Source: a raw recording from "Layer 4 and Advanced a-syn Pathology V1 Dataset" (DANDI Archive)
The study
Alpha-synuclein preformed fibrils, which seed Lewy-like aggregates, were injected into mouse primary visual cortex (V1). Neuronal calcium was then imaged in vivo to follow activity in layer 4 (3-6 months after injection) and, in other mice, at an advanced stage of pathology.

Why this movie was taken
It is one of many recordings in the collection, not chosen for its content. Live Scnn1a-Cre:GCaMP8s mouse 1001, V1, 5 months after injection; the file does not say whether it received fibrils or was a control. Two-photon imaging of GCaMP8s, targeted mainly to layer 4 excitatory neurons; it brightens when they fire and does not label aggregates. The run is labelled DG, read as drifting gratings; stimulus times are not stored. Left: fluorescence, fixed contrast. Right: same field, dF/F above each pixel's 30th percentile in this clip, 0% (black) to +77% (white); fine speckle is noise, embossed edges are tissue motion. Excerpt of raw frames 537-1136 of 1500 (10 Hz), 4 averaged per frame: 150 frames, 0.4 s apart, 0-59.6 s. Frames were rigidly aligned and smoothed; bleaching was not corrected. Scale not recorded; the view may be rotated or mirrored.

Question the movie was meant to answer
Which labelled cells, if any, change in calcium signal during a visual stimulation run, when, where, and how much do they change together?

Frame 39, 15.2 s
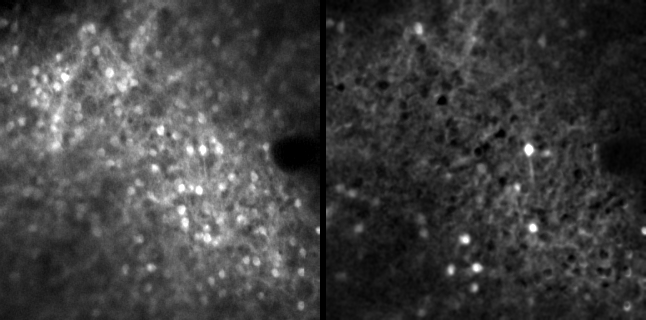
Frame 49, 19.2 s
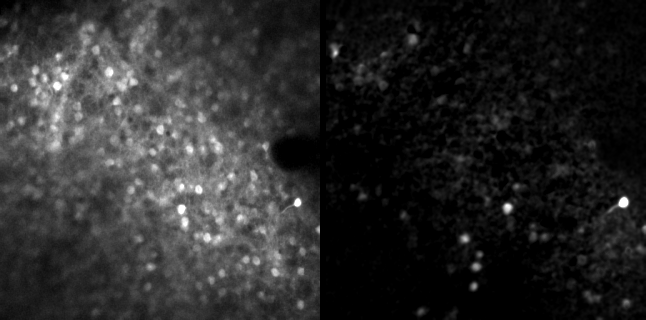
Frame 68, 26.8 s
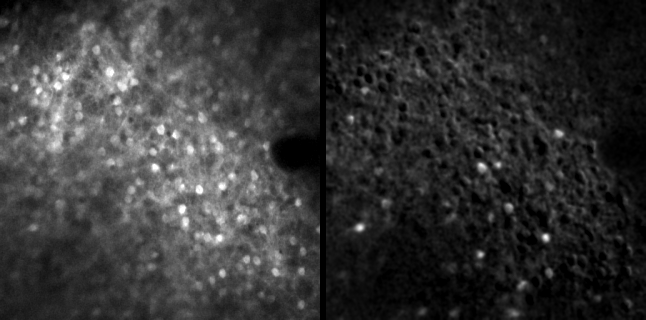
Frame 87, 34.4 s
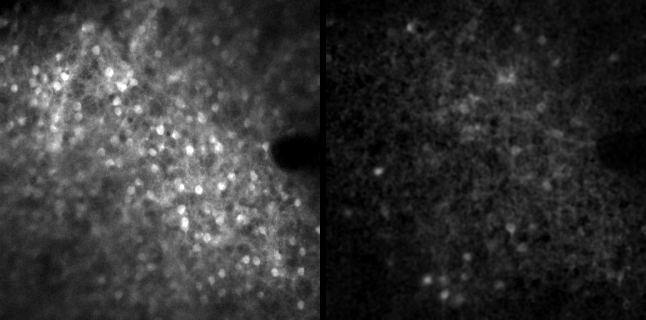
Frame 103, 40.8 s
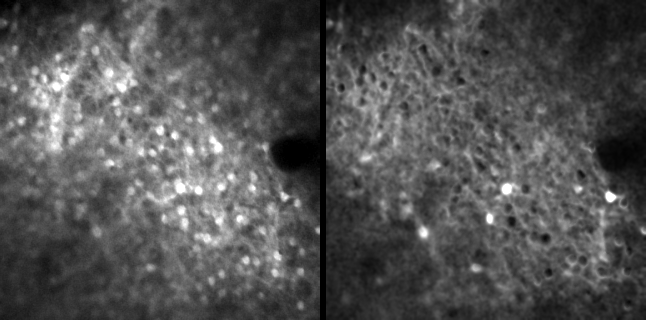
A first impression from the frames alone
The same distant neurons seem to become active together in several separate episodes. Seen: by position on the contact sheets, the mid-band soma and the below-band soma are both raised at 8.4-10.0 s, 41.2-42.4 s and 56.0 s. A lower mid-band soma joins them at about 10.0 and 56.0 s, and a soma toward the vessel at about 10.0 and 41.2 s. The notes treat these as unrelated episodes. Known: V1 neurons with similar preferences can be recruited together, and spontaneous activity can replay such groups. Inference: this could be a small ensemble returning when a grating direction repeats, or an internally generated group. It is not exclusive, since the below-band soma is also active at 15.2-19.2 s without the mid-band soma. Three episodes picked by eye could be chance.

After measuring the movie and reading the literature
Two distant neurons brighten together three times
Two well-separated visual-cortex cells really do brighten together in three spells of a one-minute movie, but no other active cell joined all three, so this looks like one of many loosely correlated pairs and not a shown returning cell group.

The test that would decide the claim, alignment to repeated gratings, cannot be run: stimulus times are not stored. Nor could the cells be found in the mouse's other runs.

What is seen holds up. A mid-band cell (A) and a cell 86 px away below the band (B) are both raised in three of three named episodes, near 8-12, 40-42 and 55.6-57 s. Two further cells, C and D, join two of three each. The rises are soma-shaped, about 0.4-0.7 dF/F after ring subtraction, and stable over ring sizes. B leads A by 1.6 s in the second episode.

Does this make a group? Only two of the four named cells return every time, and none of the other 75 active ROIs does (0.24 expected). That count detected as few as two planted full members in 30 of 30 trials, so additional full members are unlikely; part-time ones remain possible. Pairs meeting three or more times are no commoner than by shift (4 v 6.5). The wider pattern did not match either, but that test is weak: with eight planted cells it never reached the tail in more than one of three comparisons.

For A and B alone the evidence is mixed. Against mere chance: r = 0.55, still 0.48 with the population mean removed, and more joint frames than a null that follows field activity (24 v 12.2, p = 0.010). Against anything special: p is 0.08-0.15 at higher thresholds, the number of joint episodes is at chance, and 167 of 2,919 distant pairs are as strongly correlated. A and B are thus one of many correlated pairs. Shared tuning, shared state and coincidence are untested against each other.

Could processing have made it? Averaging four raw frames hides order below 0.4 s; the excerpt holds only three episodes out of 150 s; clipping flattens A's peaks; shared background raises r to 0.66 without the ring. None of these creates the soma rises, but a short excerpt makes three meetings easy to over-read.

Two other movies exceeded every shuffle for repeat pairs, and high-passed traces here gave one such pair v 0.1; both point the other way and are unexplained.

Recurring co-active groups are established in V1 layer 2/3 (PMC8376248). Nothing new is established here, and with treatment unknown nothing bears on synuclein.

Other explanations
1. A and B share tuning or receptive-field position and a stimulus recurs (about 30%). For: A-B r = 0.48 after population-mean removal. Against: no other cell recurs in all three windows and population patterns do not match, though that pattern test is weak. The deciding test, alignment to stimulus times, cannot be run: they are not stored. No convincing onset rhythm (largest spectral peak 4.2 times the mean, not formally tested).
2. Internally generated ensemble (about 7%). For: at least three of the four chosen cells coincide in 15 frames, p = 0.005, uncorrected for choice by eye. Against: only 2 of 4 members appear in all three episodes; B leads A by 1.6 s once. Needs the same cells without stimulus; the spontaneous run could not be matched.
3. Motion, focus, neuropil or processing artefact (about 3%). For: the first 6 s look displaced; the field brightens at frame 103; B and C still correlate 0.43 and 0.52 with field neuropil after ring subtraction. Against: soma-shaped, outlasting the one-frame flash, stable over ring sizes.
4. Different cells at matched positions: not supported; fixed ROIs after registration.

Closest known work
Nearest: PMC8376248 (passages read): two-photon imaging of awake mouse V1 layer 2/3; co-active ensembles recur within and across sessions, spontaneous and evoked, tested against shuffles. Same: recurring co-active groups in V1. Differs: layer 2/3 and five-minute sessions; here 60 s, mainly layer 4, and no group shown. Nothing is left as established new.
PMC11015011 (passages read): layer 2/3 V1 ensembles during drifting gratings. Differs: layer, known stimulus times.
PMC4338011 (passages read): V1 pairwise correlations during stimulation fall with distance and with preferred-direction difference; a basis for shared-tuning pairs. No repeat-episode test in the passages read.
PMC8643497 (passages read): striatal fibril seeding, layer 2/3 somatosensory cortex; higher pairwise correlation during whisking, no difference when stationary. Differs: region, layer; treatment of mouse 1001 unknown.

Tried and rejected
Left-panel trace for A: rejected, it clips. In the right panel A's soma is also mostly clipped in 11 frames (8.4-11.6, 40.8-41.2 s) and B's in 4, so peak sizes are lower limits; threshold timing is unaffected.
A-B significance as proof of an ensemble: rejected, chosen by eye and threshold-dependent.
Population-pattern similarity: r = -0.22, -0.35, 0.02, null median -0.19; ranks 0.67, 0.92, 0.17. Weak negative: over 30 plantings of 8 cells at least one of three comparisons reached the tail every time, but never two or more.
High-passed traces, against my reading: 1 pair with three joint episodes v 0.1 (0-1), and 21 v 3.4 correlated pairs.
Onset rhythm: unconvincing. Matching to other runs: failed.
Not done: raw 10 Hz frames, all 1500 frames, behaviour or stimulus alignment.

